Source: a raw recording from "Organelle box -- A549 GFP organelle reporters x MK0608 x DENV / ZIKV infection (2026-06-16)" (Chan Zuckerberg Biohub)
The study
Live human lung adenocarcinoma cells (A549), each well carrying one GFP organelle marker and one mCherry virus reporter, are filmed with or without virus, and with the antiviral MK-0608, which blocks viral genome replication, or its solvent DMSO.

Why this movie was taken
It is one of 16 fields of well D1 (dengue virus plus 30 uM MK-0608), part of a collection comparing infection and drug arms; nobody chose it for what it shows. Top left: GFP-SEC61B, marking the endoplasmic reticulum (ER). Top right: label-free phase, one plane. Bottom left: mCherry pAL40, the dengue infection sensor. Bottom right: merge, GFP green, sensor magenta. From general knowledge, not the record, such sensors are anchored in the ER and move into the nucleus once the viral protease cuts them. Spinning-disk confocal; four frames, at 0, 6, 12 and 18 h after the first; filming began an unstated few hours after virus was added, dose not given. 0.353 µm per pixel. GFP is a maximum projection that may not span the whole cell depth; gamma 0.7, and the brightest parts can saturate. Bleaching, drift and focus are uncorrected. Cells can move, divide or detach unseen between frames. Fields of one well may overlap and are not independent replicates.

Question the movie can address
In dengue-exposed, MK-0608-treated cells, where is the sensor signal over 18 h, how does it vary between cells, and do the ER or the cells change?

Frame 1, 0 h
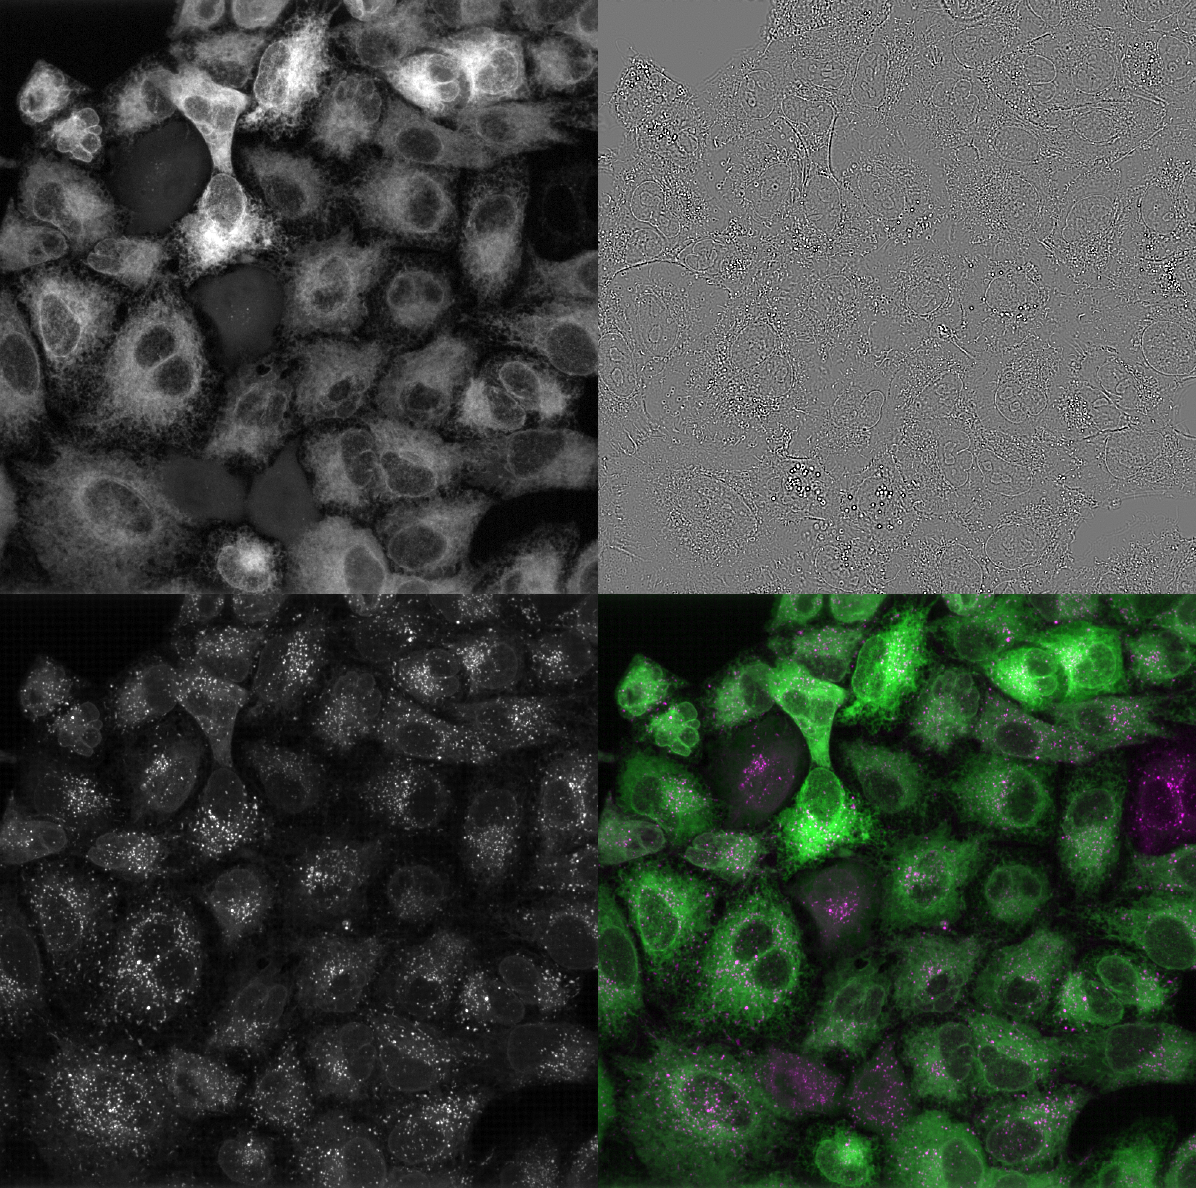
These A549 cells carry two reporters tied to the ER, the membrane network that includes the nuclear envelope and on which dengue virus translates and copies its genome. GFP-SEC61B, a subunit of the protein-translocation channel, marks that membrane. The sensor generally sits there too, until the viral protease NS2B-NS3 cuts it and its mCherry part enters the nucleus. MK-0608, a nucleoside analogue, should stop the viral polymerase from making new genomes, so little protease should build up; the movie tests whether the sensor stays out of nuclei for 18 h.

At this first time point, hours after virus was added, most cells show no clear sign of cleavage: nuclei look darker than the surrounding cytoplasm in the sensor channel. The sensor forms a faint haze and nuclear rim plus many bright puncta, often clustered beside the nucleus. The puncta are probably lysosomes or autophagosomes holding acid-resistant mCherry, though aggregates are possible.

The ER looks intact, a lacy network with sharp nuclear rims. SEC61B level varies widely, and a few cells have only weak, diffuse GFP yet still carry sensor puncta, so the puncta do not depend on strong SEC61B expression. Several cells have two or lobed nuclei. Nothing here shows which cells are infected.

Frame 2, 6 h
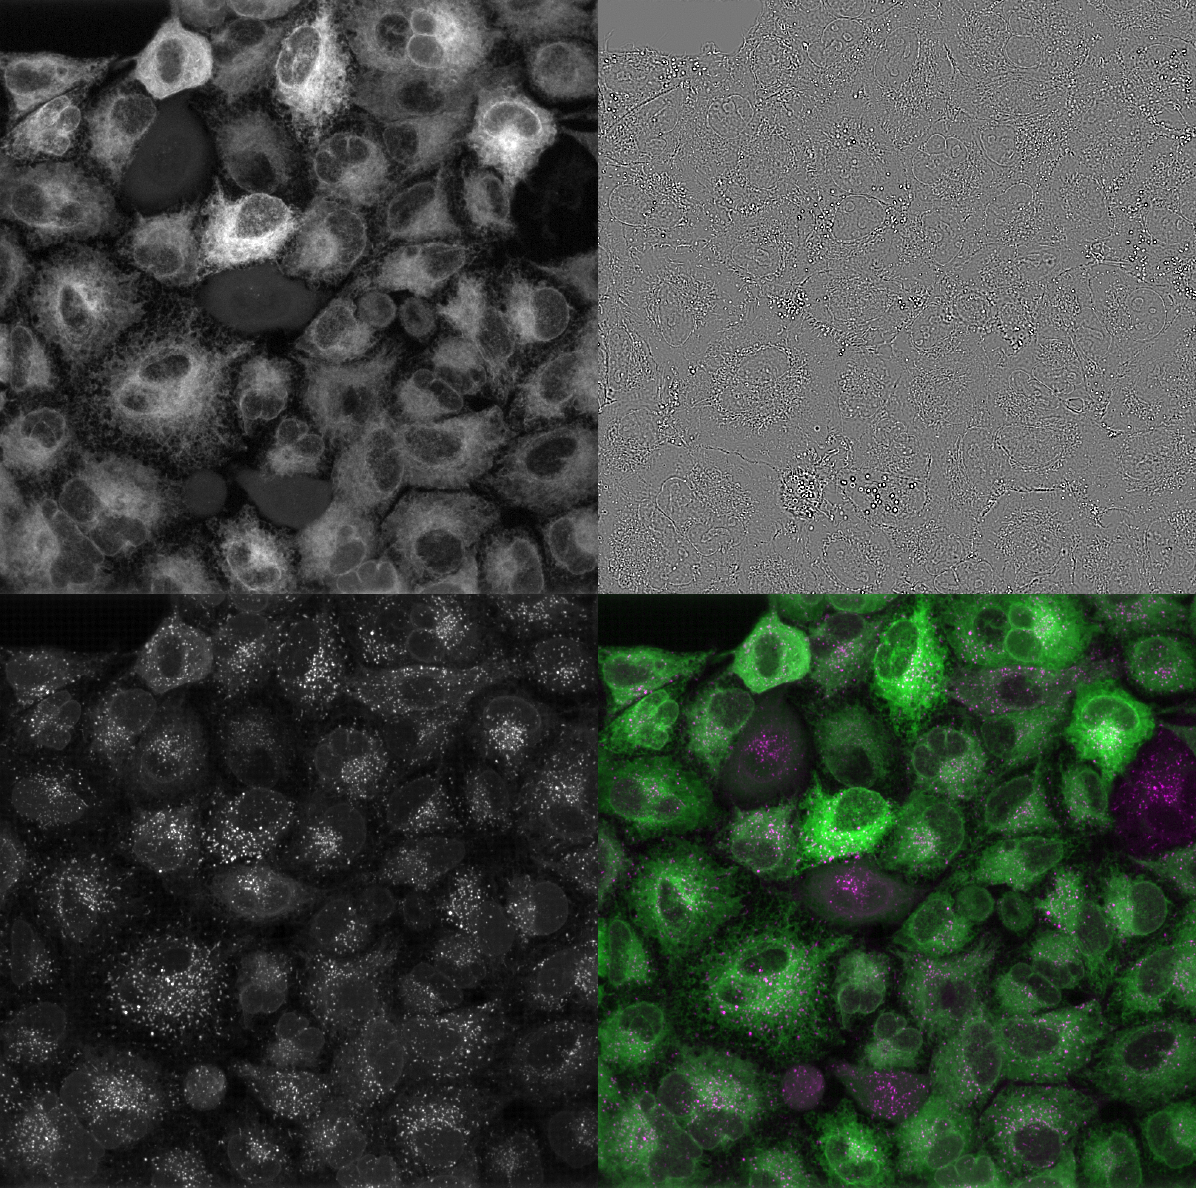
Six hours on, the sensor still shows no convincing shift into nuclei. Most nuclei remain as dim as or dimmer than the surrounding cytoplasm, and the signal stays in haze, rims and juxtanuclear puncta. Some cells, notably one weak-GFP cell, have haze across the nuclear region, too faint to call cleavage. This fits low protease activity under MK-0608, but uninfected cells would look the same.

The cells themselves are motile. The two SEC61B-bright cells that had been joined by a narrow neck have probably moved apart: one now sits at the sheet's edge with few puncta, the other has many. Cells have also filled one open gap and advanced into another. A weak-GFP cell appears to have rounded into a compact, granular ball, entering mitosis or dying; its diffuse sensor is not evidence of cleavage, since rounding obscures the nucleus. The ER stays lacy with sharp nuclear rims in most spread cells, so there is no field-wide collapse.

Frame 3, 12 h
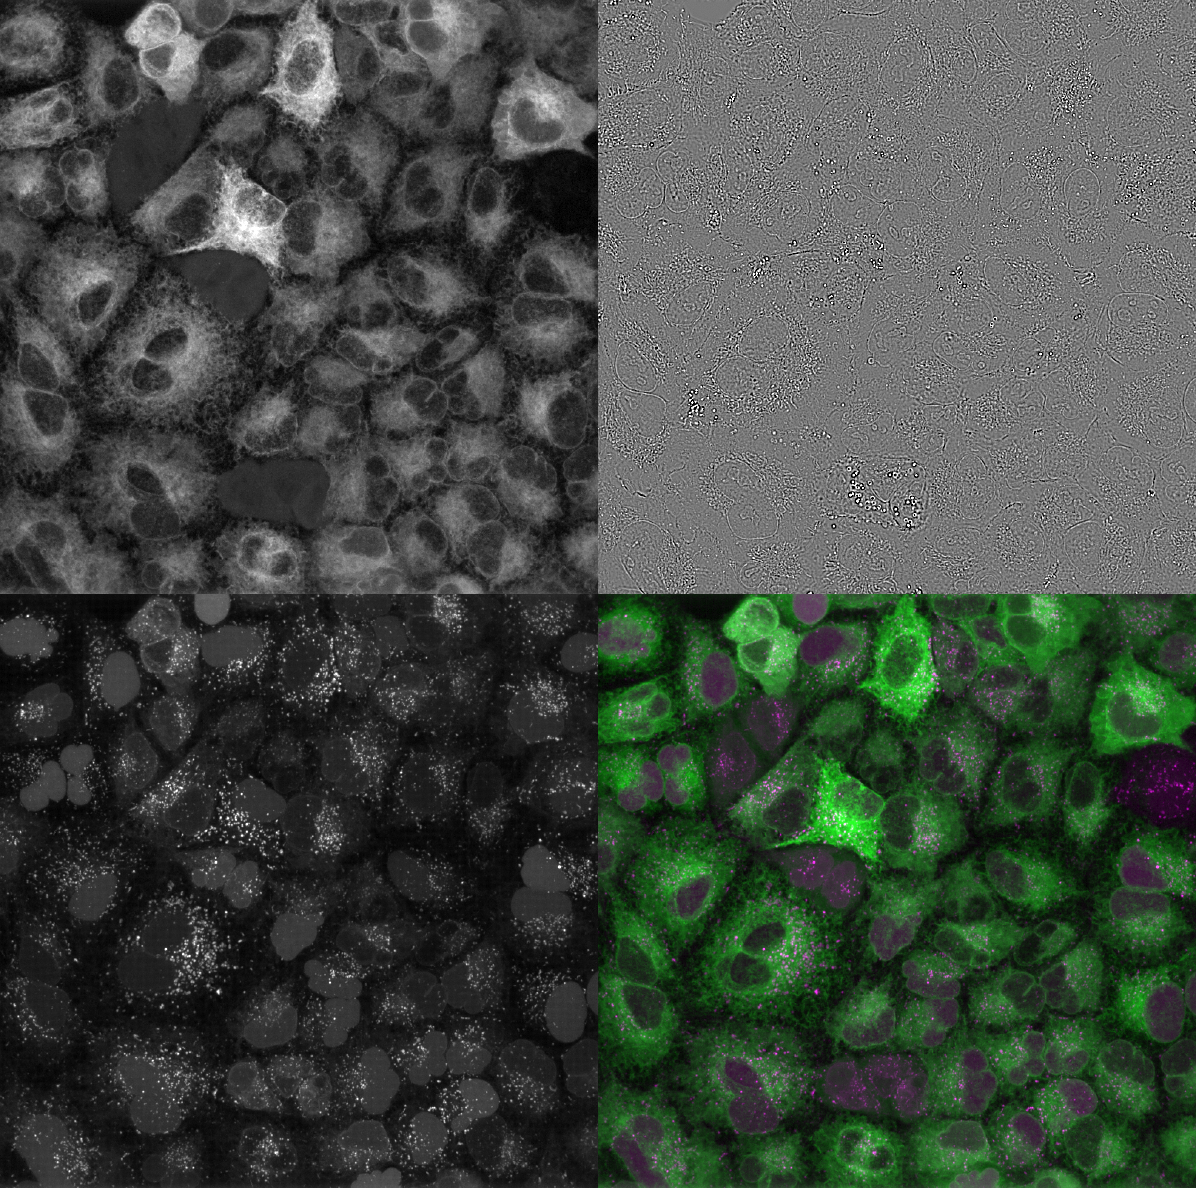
Dengue protease has probably become active in many cells: the sensor now fills numerous nuclei that were dim at 6 h, evenly and brighter than the surrounding cytoplasm, as expected once its mCherry part is cut free from the ER. In uninfected fields of the same collection, with or without MK-0608, nuclei stay unfilled, so infection is a likelier cause than drug or time in culture. MK-0608 has not prevented cleavage but may have delayed it: in one dengue field given only DMSO, some nuclei were already filled at 6 h, and nearly all are filled, more brightly, at 12 h. The drug may block replication only partly, or incoming genomes may have been translated enough to make protease.

Cells differ sharply. Some nuclei are strongly filled while neighbours stay dark, including several SEC61B-bright cells, although the star-shaped bright cell's nucleus is already about twice as bright as its cytoplasm. In some multinucleate or lobed cells, the nuclear bodies fill together, consistent with shared cytoplasm. Puncta persist, so they are probably a separate pool.

The ER remains lacy with sharp rims, so the sensor's shift precedes any visible ER collapse. The sheet has nearly closed its upper gap, and cells have kept dividing. The upper weak-GFP cell and the SEC61B-bright cell at the sheet's edge are each now probably two cells. Three weak-GFP cells lie where two did, so the rounded ball was probably in mitosis.

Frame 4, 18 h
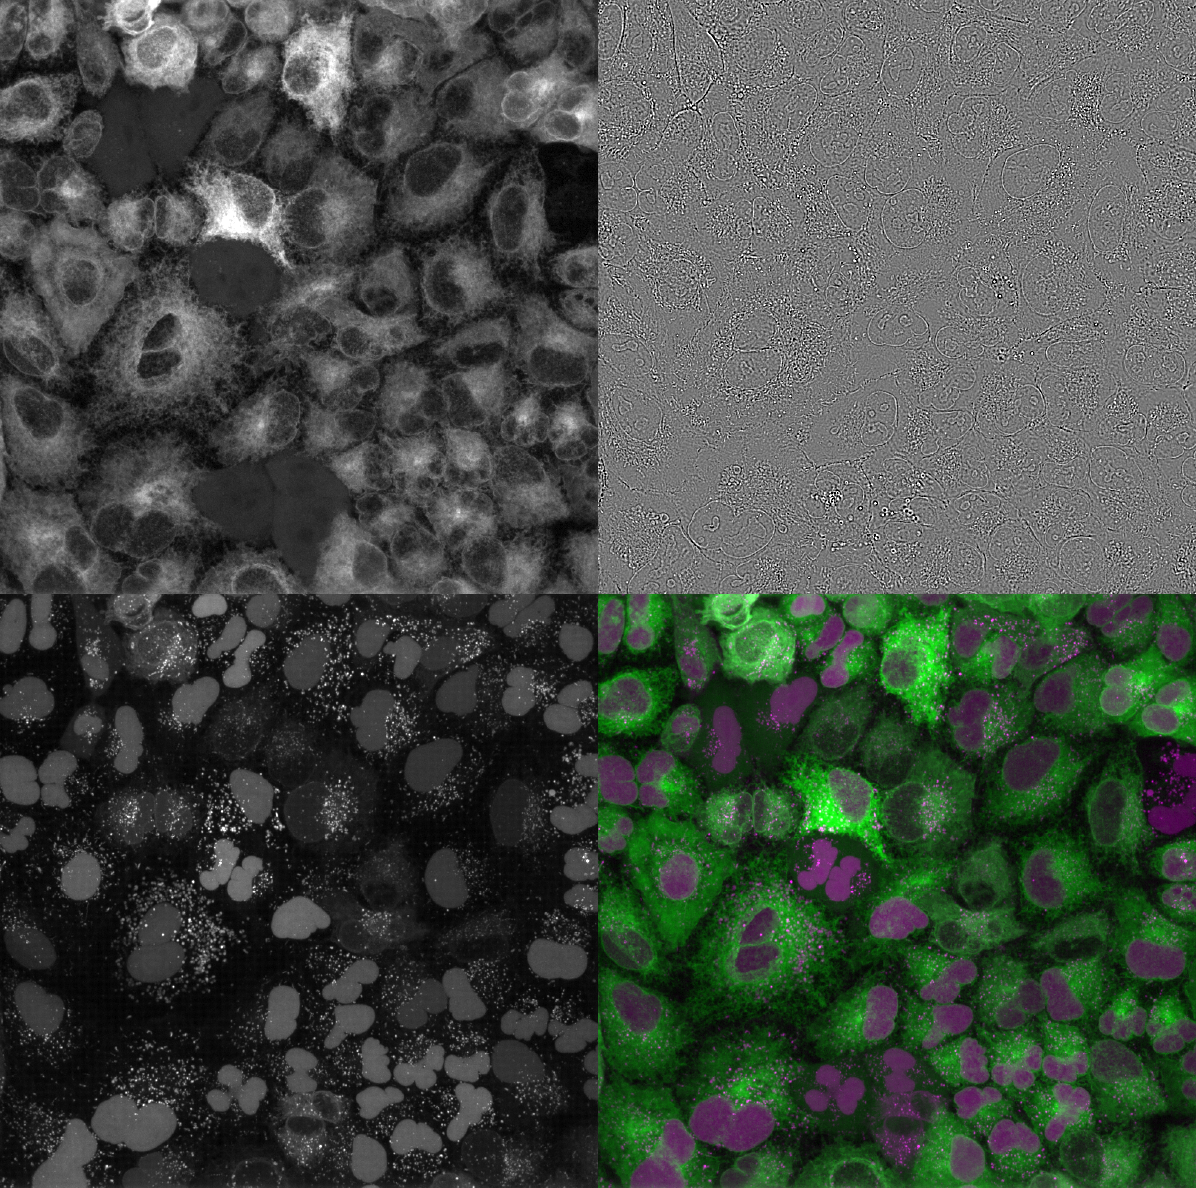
Sensor cleavage has spread to most cells and gone further within them. Nuclei are now brightly and evenly filled while the surrounding haze is dim, as expected if the protease has freed much of the ER-anchored pool. Late converters include the large binucleate cell, whose two dark nuclei filled together, an upper SEC61B-bright cell, and both daughters of the upper weak-GFP cell. The star-shaped SEC61B-bright cell and the middle weak-GFP cell, already partly filled at 12 h, have gone further. SEC61B level therefore does not simply decide which cells convert.

About a dozen nuclei stay dark or only slightly filled beside bright neighbours, including the SEC61B-bright pair at the former edge and two in the lower weak-GFP group. Their cells may be uninfected, delayed or better protected by MK-0608. A SEC61B-positive cell next to the star-shaped one has probably divided since 12 h, leaving a mirror-image pair with dim nuclei. MK-0608 did not keep the sensor out of nuclei, but filling is weaker than in a dengue field given DMSO, which fits partial inhibition.

The ER stays mostly lacy. In a few small cells, SEC61B is modestly denser in the hollow of kidney-shaped or lobed nuclei, but across the field such patches are no more frequent than in uninfected fields. In the DMSO dengue field, compact bright ER masses beside the nucleus are common. Zika virus gathers ER beside the nucleus into replication compartments [PMC10754076], so these masses are consistent with strong replication, and their scarcity here with the drug restraining it. No widespread death is visible.

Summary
The sensor is generally held at the ER, the membrane on which dengue translates and copies its genome; when the viral protease cuts it, its mCherry part enters the nucleus. MK-0608 should limit this by blocking genome synthesis. At 0 and 6 h the cells kept most of the sensor in cytoplasmic haze, nuclear rims and puncta, and nuclei were mostly no brighter than their surroundings. By 12 h many nuclei had filled, and by 18 h most had, brightly, as the haze dimmed. That sequence suggests protease activity built up to a visible effect between 6 and 12 h, then continued. Puncta persisted, and uninfected cells have them too, so they are probably a separate pool that does not report infection.

Cells moved, closed the gap in the sheet and stayed mostly spread. They also kept dividing: between 6 and 12 h the upper weak-GFP cell, the SEC61B-bright edge cell and probably the rounded lower weak-GFP cell each gave two, and another cell probably divided between 12 and 18 h.

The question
Largely answered for where the sensor is: outside most nuclei at 0 and 6 h, in many nuclei at 12 h, in most at 18 h. Cells vary in timing and extent; at 18 h about a dozen nuclei stay dark or dim beside filled ones, and both strong and weak SEC61B cells convert. The ER stays mostly lacy throughout, with only modest juxtanuclear density in a few small cells at 18 h. No widespread death is visible. In one uninfected field each with MK-0608 and DMSO, nuclei did not fill, so the cleavage is very probably viral. In one dengue field with DMSO, filling was visible by 6 h, near complete at 12 h and brighter, with compact ER masses; two further fields of this drug well resembled this movie. MK-0608 therefore probably delayed and weakened infection without stopping it. This compares one well per arm, and the movie cannot show who is infected or how much genome is copied.

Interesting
1. Compact juxtanuclear ER masses were common in a DMSO dengue field but not here, although most nuclei here had filled. Protease able to cut the sensor may need less genome copying than large replication compartments do. Deeply lobed nuclei do not track with the masses: they were present here at 0 h and also occur in uninfected cells. Confidence is moderate for the ER difference, low for the cause. Staining for double-stranded RNA and NS3, and measuring ER density and nuclear shape in all arms, would test it.

2. The large binucleate cell kept both nuclei dark at 12 h and filled both by 18 h, while many smaller cells converted earlier. Shared cytoplasm probably sets a common state; a larger volume might dilute protease and delay conversion. Confidence is moderate for the first, low for the second. Frequent imaging, relating conversion time to cell area, would test both.

3. Apparent sister cells tended to match. The two upper weak-GFP daughters both filled between 12 and 18 h, to within about 20% of each other, while the SEC61B-bright pair stayed dark and the later mirror-image pair was dim in both cells. Sisters may inherit similar amounts of viral genome, protease or sensor; recent division might also postpone filling. Confidence is low, with six-hour gaps and few pairs. Lineage tracking at ten-minute intervals, comparing sisters with unrelated neighbours, would test it.

